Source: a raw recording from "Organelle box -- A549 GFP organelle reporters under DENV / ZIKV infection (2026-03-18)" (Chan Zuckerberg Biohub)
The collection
Live human A549 lung adenocarcinoma cells, each well carrying one GFP-tagged organelle marker, were imaged in 3D every 6 hours on a spinning-disk confocal, either uninfected (two replicate wells) or infected with Dengue or Zika virus. For this marker there are 18 uninfected, 9 Dengue and 9 Zika fields. Fields of one well may overlap and are not independent replicates.

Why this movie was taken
It is one uninfected control field, from well A1, and was not chosen for what it shows. Left: GFP-tagged MAP4, a marker for microtubules, as the archive's maximum projection, which may not span the cells' whole depth. Right: label-free phase reconstructed from brightfield, one plane. There are only 4 frames, at 0, 6, 12 and 18 h after the first frame, so cells can move, divide or detach unseen between them. Scale 0.353 µm per pixel. Fluorescence is shown at fixed contrast with gamma 0.7, and the brightest parts can saturate; bleaching, drift and focus were not corrected. The archive's predicted nucleus and membrane channels are not shown.

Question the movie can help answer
Without virus, what do the cells and their MAP4 signal look like over 18 h, and what, if anything, changes, as a baseline for the infected wells?

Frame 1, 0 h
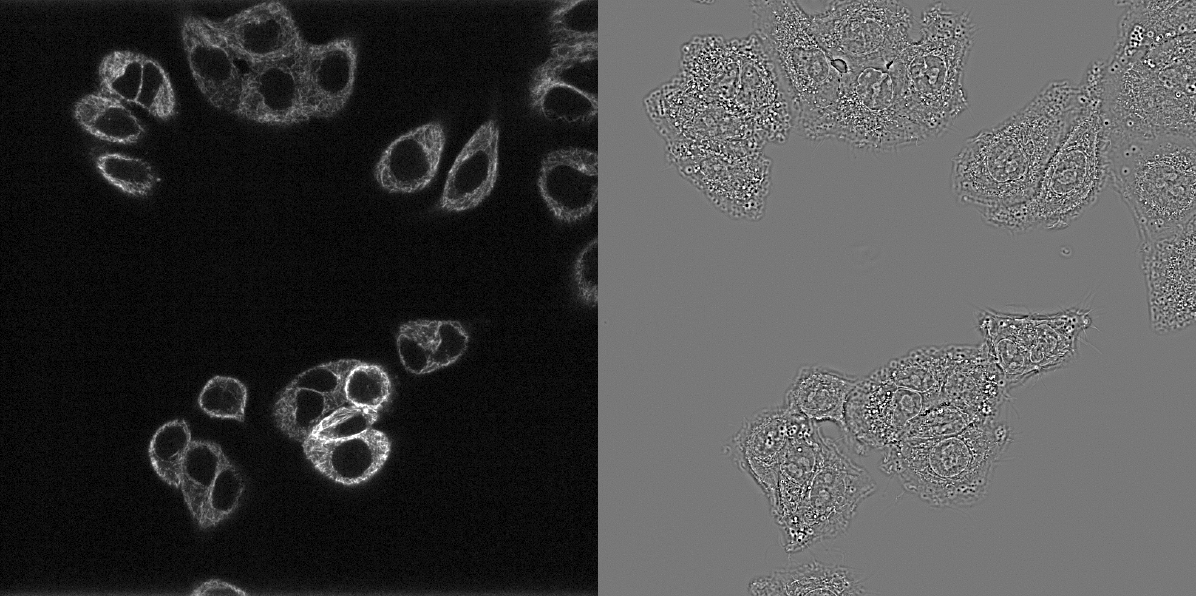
These A549 cells are lung epithelial tumour cells growing as small islands with open substrate between them. MAP4 binds along the sides of microtubules and stabilises them, so its GFP tag reports the microtubule network that positions organelles, carries vesicles and is rebuilt into a spindle at division. In other work, Zika virus reorganises microtubules into cages around its replication sites near the nucleus; this uninfected field shows what growth and time alone do.

At the start the cells are in interphase: MAP4 forms a fine mesh around dark nuclei that exclude it, and no spindle or condensed chromosomes are evident. Microtubules already crowd the nuclear rim in many cells, so a perinuclear ring alone would not signify infection. Phase shows flat margins reaching well beyond the MAP4 signal, probably because the thin cell edges lie outside the projected depth, so the visible network is not the whole array.

The cells differ in MAP4 brightness. In the lower central island, a compact cell with a ring-like array and two neighbours with dense bundles outshine the rest, through higher reporter expression, greater thickness or tighter packing. Several paired nuclei share a microtubule mesh, separated only by thin strands; these may be binucleate cells or tightly apposed neighbours.

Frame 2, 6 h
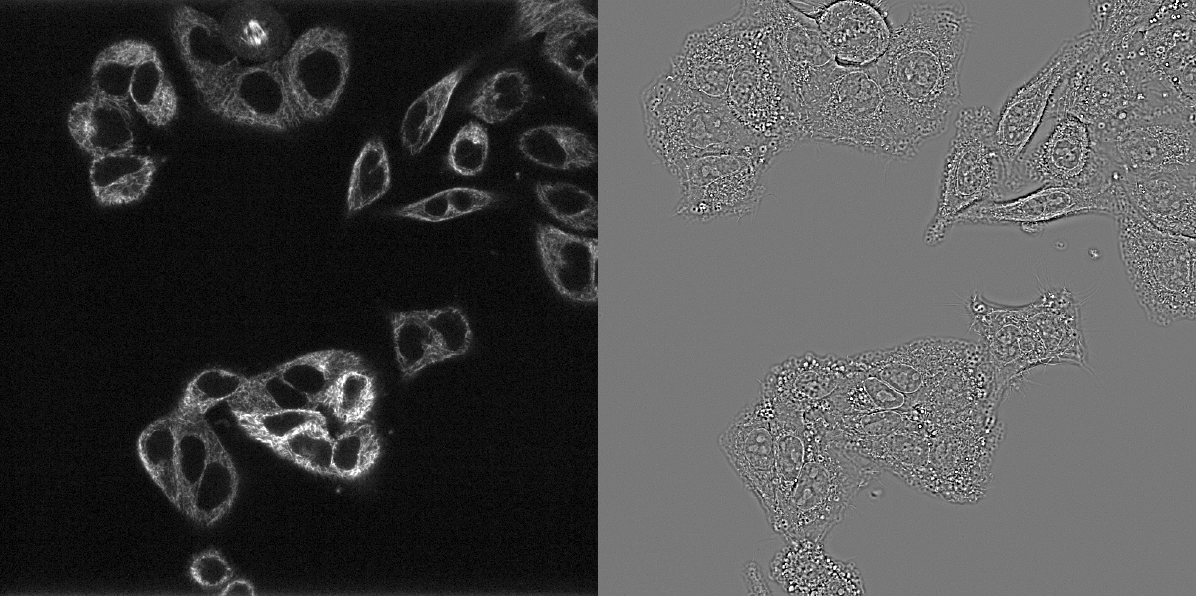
The uninfected population is proliferating. In the upper island, one cell has rounded up and gathered its MAP4 into a compact bipolar spindle about 10 µm long, leaving the surrounding cytoplasm dim. Its interphase network has evidently been taken apart and its tubulin reused; rounding, clear in phase, gives the spindle room. A band of coarse grains crosses the spindle's midplane in phase, probably aligned chromosomes, which favours metaphase.

Elsewhere cells appear to have divided between frames. The pair of cells facing the gap beside the upper island is replaced by four small, tapered or rounded ones. Their MAP4-free nuclear areas are about 50–80 µm² where the pair had about 110 and 140, as expected if both divided, although the arrival of neighbours cannot be excluded. In the bright lower island, the bottom cell's single nucleus of about 130 µm² is replaced by two of about 70, separated by a thin MAP4-lined strand. Some earlier paired nuclei may likewise be recent daughters pressed together. The compact ring-like cell now has a wider mesh, as expected if it has respread.

The cell between the two lower groups, already touching both through thin margins, now has a MAP4 mesh continuous with theirs. Rounding, spindle assembly and bright perinuclear arrays therefore all occur without virus.

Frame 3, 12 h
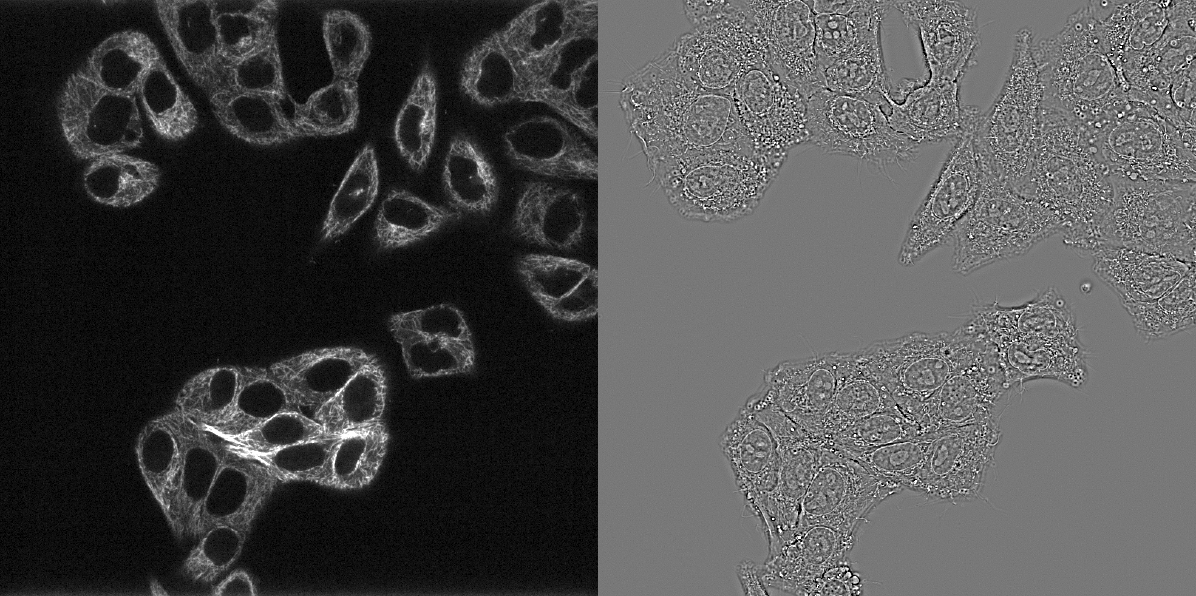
The uninfected cells have completed mitosis and are closing up their islands. In the upper island the rounded cell and its spindle are gone, and only interphase meshes around intact nuclei remain. Four cells have become six: the left and bottom large nuclei persist, while the mitotic cell and the large cell beside it are replaced by four smaller nuclei, two of them bordering a new gap. Both cells therefore probably divided, although six hours is too long to assign every daughter with certainty.

The lower island keeps about ten nuclei, so its change is mostly rearrangement. The central paired nuclei have moved from about 8 to 25 µm apart, favouring separate neighbours over one binucleate cell. The ring-like cell has spread and its dense array has loosened, suggesting much of its brightness came from compact shape. As the clefts close, the bright cells that already held bundles at the start stretch into tapered ends along the contact zone, and their parallel microtubule bundles follow, probably aligned by cell elongation and crowding. The bundles are thus extended and realigned more than newly made.

The square cell at the lower island's tip, attached to it by thin cytoplasm in phase, still has two nuclei about 12 µm apart sharing a central MAP4 focus, so it may be truly binucleate. Thick bundles, like perinuclear arrays, are part of the virus-free baseline.

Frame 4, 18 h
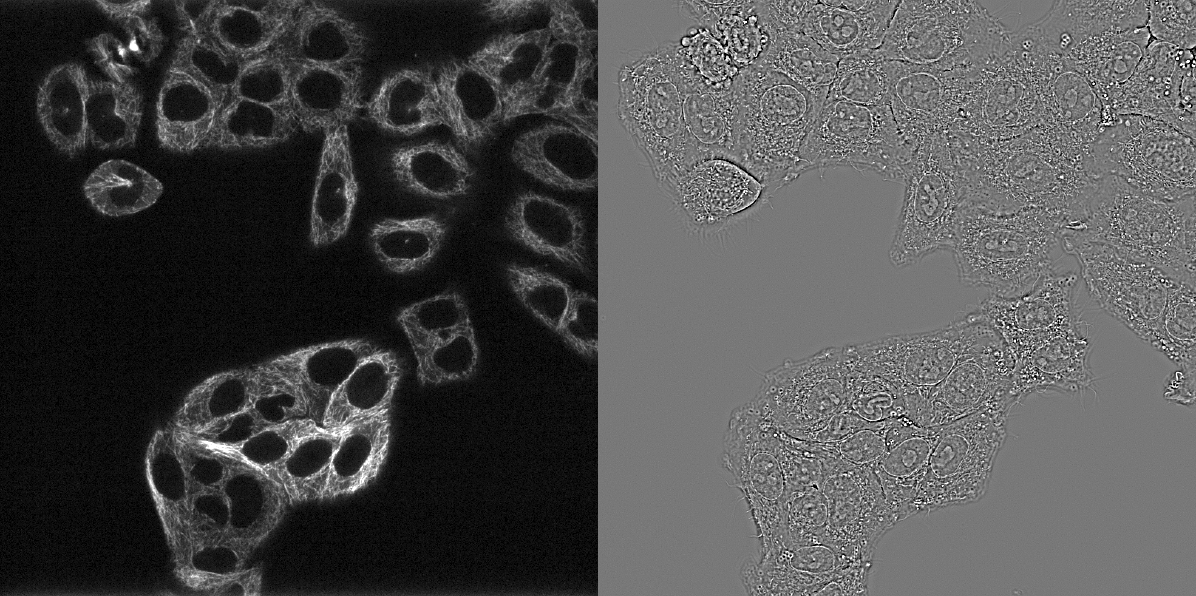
The uninfected cells are still proliferating and are joining their islands into a sheet. Beside the upper island's outer edge, a cell is finishing division. Two rounded, blebbing bodies meet at a narrow waist, and two intense MAP4 foci about 5 µm apart face each other across it with a dim gap between, while filaments reform around the dark centre of each body. This fits telophase, with the spindle's midzone bundles gathered into the bridge between daughters; a dying cell would not be expected to build so symmetrical an array. Blebbing then probably reflects cortical tension during division. Nearby, another cell has rounded up with MAP4 streaks converging near its nucleus, so it may be entering mitosis.

In the lower island, two nuclei of about 140–150 µm² are each replaced by a pair of about 60–80 µm², some indented around MAP4-rich cytoplasm. Divisions between frames are the likeliest cause; the indentations could be centrosomal arrays pressing on early-G1 nuclei, or lobing. The parallel bundles persist along the contact zone.

The cleft in the upper island has closed, and the paired-nuclei cell now bridges the upper and lower groups in phase, though the MAP4 meshes still look separate. Its nuclei lie only slightly farther apart, about 15 µm, still in one mesh with a small MAP4-free body between them, so binucleation remains plausible. Rounding, blebbing, indented nuclei and bundles thus belong to the virus-free baseline.

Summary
MAP4 binds along microtubules and helps stabilise them, so its GFP tag shows the network that organises the cytoplasm in interphase and is rebuilt into a spindle at mitosis. At 0 h these uninfected A549 cells formed islands with fine interphase meshes, often densest around the nucleus. By 6 h one upper-island cell had rounded around a bipolar, probably metaphase spindle, and three other cells had apparently divided unseen: a pair became four small cells, and one large lower-island nucleus became two half-sized ones. By 12 h the spindle was gone and four smaller nuclei stood in place of the mitotic cell and its large neighbour. By 18 h two more lower-island nuclei had each been replaced by a smaller pair, one cell was in telophase with MAP4 foci flanking the bridge between its daughters, and another was rounding. Cells also spread and moved together. Parallel microtubule bundles, present in the brightest lower cells from 0 h, stretched along the closing contact zone at 12 and 18 h. By 18 h the upper cleft had closed and the islands were joining.

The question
The movie answers the question partly. Without virus, the cells kept spreading, joining and dividing: they covered about 36% of the field in phase at 0 h and 56% at 18 h, and coverage also rose in two other uninfected fields, one in each control well. Interphase cells kept filamentous MAP4 meshes in all four frames, and typical brightness within the meshes changed by less than about 10%. No field-wide collapse or common perinuclear cage developed. Individual arrays did change: a spindle at 6 h, realigned bundles at 12 and 18 h, and indented nuclei and paired midzone foci at 18 h. Similar paired foci occur in another uninfected field and in a Zika field, so they mark division. Perinuclear crowding and strong brightness differences between cells are also baseline, so none of these alone indicates infection. MAP4 area should not be read as network size, because flat margins lie outside the visible signal and narrowed somewhat as cells spread. Six-hour gaps hide divisions and deaths, and these few overlapping-prone fields cannot give their normal frequency or separate expression from thickness or focus.

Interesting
1. Parallel bundles along the lower contact zone (12 and 18 h) could mean that closing contacts align or stabilise microtubules. The same bright cells already held bundles at 0 h, so high MAP4 expression may promote them and elongation merely orient them. Image faster with a junction marker, and stain untagged cells for tubulin and acetylated tubulin.

2. The pair of nuclei in the square cell at the lower island's tip stays 12–15 µm apart from 0 to 18 h without a clear boundary, around a shared MAP4 focus. A small MAP4-free body, about 3–4 µm wide, lies between them at 12 and 18 h and could be a micronucleus or a vacuole. It may be one binucleate cell after failed cytokinesis, or daughters still joined by a bridge. I am moderately confident of binucleation. DNA, membrane, centrosome and midbody markers would decide.

3. At 18 h some lower-island nuclei are small and indented around MAP4-rich cytoplasm. Their halved area makes recent division likely; that centrosomal arrays shape the indentations is less certain, and lobing remains possible. Frequent imaging with histone and centrosome labels, plus brief nocodazole treatment, would test whether microtubules produce the indentations.

